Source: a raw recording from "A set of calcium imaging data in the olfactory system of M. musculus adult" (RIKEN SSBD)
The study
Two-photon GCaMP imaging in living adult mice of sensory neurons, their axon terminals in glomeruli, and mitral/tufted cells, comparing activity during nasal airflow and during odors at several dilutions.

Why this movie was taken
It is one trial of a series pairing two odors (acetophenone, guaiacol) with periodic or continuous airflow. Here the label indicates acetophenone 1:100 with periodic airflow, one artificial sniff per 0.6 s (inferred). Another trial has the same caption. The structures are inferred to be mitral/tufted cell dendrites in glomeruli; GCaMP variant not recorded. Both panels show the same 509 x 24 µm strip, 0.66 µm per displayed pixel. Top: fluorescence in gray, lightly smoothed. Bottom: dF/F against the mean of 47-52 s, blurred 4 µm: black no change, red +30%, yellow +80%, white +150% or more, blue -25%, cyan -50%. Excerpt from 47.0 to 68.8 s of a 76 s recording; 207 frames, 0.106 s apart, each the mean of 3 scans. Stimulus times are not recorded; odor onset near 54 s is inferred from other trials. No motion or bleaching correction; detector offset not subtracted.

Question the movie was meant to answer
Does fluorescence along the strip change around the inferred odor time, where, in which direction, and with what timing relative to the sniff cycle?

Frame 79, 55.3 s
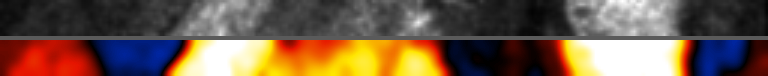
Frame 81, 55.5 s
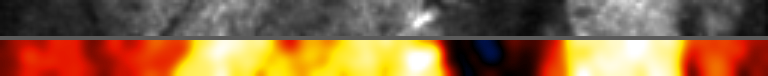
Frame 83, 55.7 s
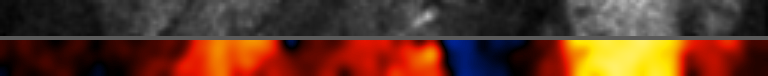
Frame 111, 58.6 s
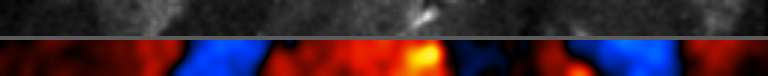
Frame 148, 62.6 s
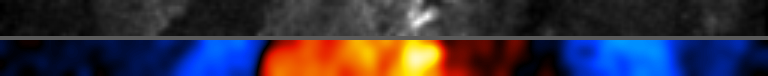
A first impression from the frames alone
Mid-strip skips one beat near the inferred odor end, then restarts at a new phase. The kymograph through the mid-strip shows evenly spaced volleys, one gap with calcium slightly below its mean near 60.6 s, then near-full-size volleys from 61.1 s. The notes put the peaks either side of the gap about 1 s apart, while the far-end tuft kept its 0.6 s clock. The order between the groups reverses: mid-strip led by about 0.14 s before and trails by about 0.25 s after. Residual odor after valve closure, carried by the air pulses, is the likely cause (inference). It does not by itself explain why one beat is lost completely and the next is full-sized. An inhibitory pause or brief input failure at odor offset is possible.

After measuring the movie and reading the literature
After acetophenone, one bulb region fires at shifted sniff timing
In both of two trials from one imaged strip, when acetophenone pulses ended, a patch of a mouse's smell center was silent at its usual moment in the artificial sniff cycle, then fired once per sniff for the 7 seconds still shown, about 0.4 s later (or 0.2 s earlier) in each 0.6 s cycle; this did not happen in the one weaker guaiacol trial.

What cannot be tested comes first. There is no odor or airflow trace, no imaging of sensory axons, and no dilution-matched guaiacol trial. The cause, and whether it is special to acetophenone, stay open.

What is seen is clear. The mid-strip, probably one or more glomeruli viewed through mitral/tufted dendrites (inferred in the record), fires ten strong volleys during acetophenone, each about 0.15 s before the left tuft, whose 0.599 s rhythm serves as an airflow clock. Nothing comes at the expected 60.75 s. A volley of nearly full size comes at 61.12 s, and all 13 volleys to the end of the excerpt lag the tuft by 0.22 to 0.28 s. The first reader's timings and order reversal are right. The second acetophenone periodic trial repeats it: gap 0.98 s, lag +0.24 to +0.28 s. In both, 25 of 25 mid-strip bins jump by 0.38 to 0.40 s modulo 0.6 s.

In the one guaiacol periodic trial no bin moves by more than 0.01 s. In three continuous-air trials the mid-strip stops after ten volleys, which implies that the odor itself was pulsed (inference). Guaiacol was ten times more dilute, so a strong-stimulus effect is possible.

"Skips a beat" is one of two readings: the same beat delayed by 0.37 s gives the same 0.97 s gap. It is not a return to the weak pre-odor rhythm, which has its trough where the late volley peaks.

Residual odor is likely involved but does not explain everything. Lower concentration lengthens latency (PMC6306510), yet the jump is complete in one cycle, and lag then stays flat while amplitude falls by a third. Trailing guaiacol volleys, which suggest lingering odor, do not shift. Region D restarts at the same late phase in 2 of 2 trials, which favors a shared cause, in the nose or in odor transport. Against a single simple cause, D restarts 6 s later than the mid-strip, B stays silent, and A and both tufts keep their phase.

One argument I made before failed its check. A fires in the gap, but it skips the first cycle in 3 of 3 acetophenone trials and fires ten times, ending one cycle late. Its volley there does not prove that odor arrived in that cycle, so odor transport is a stronger rival than I first gave.

Display averaging and saturation cannot produce a jump in one region only. The nearest paper opened, PMC13066794, reports persistent OFF activity in mouse bulb; a sniff-phase shift is not in the passages read. The likely source, Iwata et al. 2017, could not be read and may show this.

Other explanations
1. Delivery or transport, 20%: odor was pulsed (10 volleys even in continuous air, 3 of 3), and residual odor may reach the epithelium from tubing or backflow at another phase of the air pulse. For: shared late phase; no sensor trace. Against: not seen in 1 of 1 guaiacol trial, but that odor was ten times more dilute. My earlier argument from region A is withdrawn.
2. Concentration latency alone, 10-15%: lower concentration lengthens latency (PMC6306510). For: lag grows 0.22 to 0.28 s. Against: jump complete in one cycle at nearly full size; lag then flat while amplitude falls by a third.
3. Bulb circuit, 10-15%: offset inhibition or its release puts output near antiphase. For: late peak falls at the trough of the weak pre-odor rhythm. Against: nothing decisive; D's shared phase is equally compatible with a peripheral cause.
4. Missing air pulse, <2%: both tufts peak on time through the gap.
5. Imaging artefact, <1%: neighbors in the same frames are unaffected.

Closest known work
Nearest opened: PMC13066794 (passages read): persistent OFF activity in mouse bulb, anticorrelated with ON activity, acetophenone among the odors. Left as new: one region's volleys moving to another sniff phase at offset; no such shift in the passages read.
PMC6306510 (passages read): higher concentration shortens mitral/tufted latency; graded, not an abrupt change after offset.
PMC7378796 (passages read): sniff-locking of sensory and output neurons; odor offset not treated in the passages read.
PMC3027679 (passages read): nasal flow reshapes odor responses in rat; post-odor phase not treated in the passages read.
PMC13116878 (passages read): airflow-driven basal activity; cites Iwata.
PMC4672005 (abstract only): adaptation resembles lower concentration in mitral/tufted time courses.
PMC4208450, PMC3626767 (abstracts only): retronasal odor responses, relevant to backflow.
Iwata et al. 2017: no PMC id found, not opened; could contain this.

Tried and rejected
- Missing air pulse: both tufts keep time.
- Return to the pre-odor phase: pre-odor peak is near -0.1 s, not +0.27 s.
- Mixing of two areas: 25 of 25 bins shift alike in both trials.
- Saturation hiding a size change: saturated mid-strip pixels 0.4-0.5% in odor and after, trials 51 and 52.
- Projection, averaging, excerpting: row-averaging cannot shift 25 bins alike while neighbors stay; 3-scan averaging to 0.106 s blurs onsets but not a 0.37 s jump; common display baseline 47-52 s affects size, not phase. The excerpt ends at 68.8 s of 76 s, so the end of the effect is unseen.
- Repeated frames: none identical.
- My own claim that A's volley in the gap shows on-time residual odor: withdrawn, since A skips cycle 1.
- Region C: set aside; it adjoins the mid-strip and may be out-of-focus light.
- Generic offset effect: absent in 4 of 4 other-condition trials, with odor and dilution confounded.

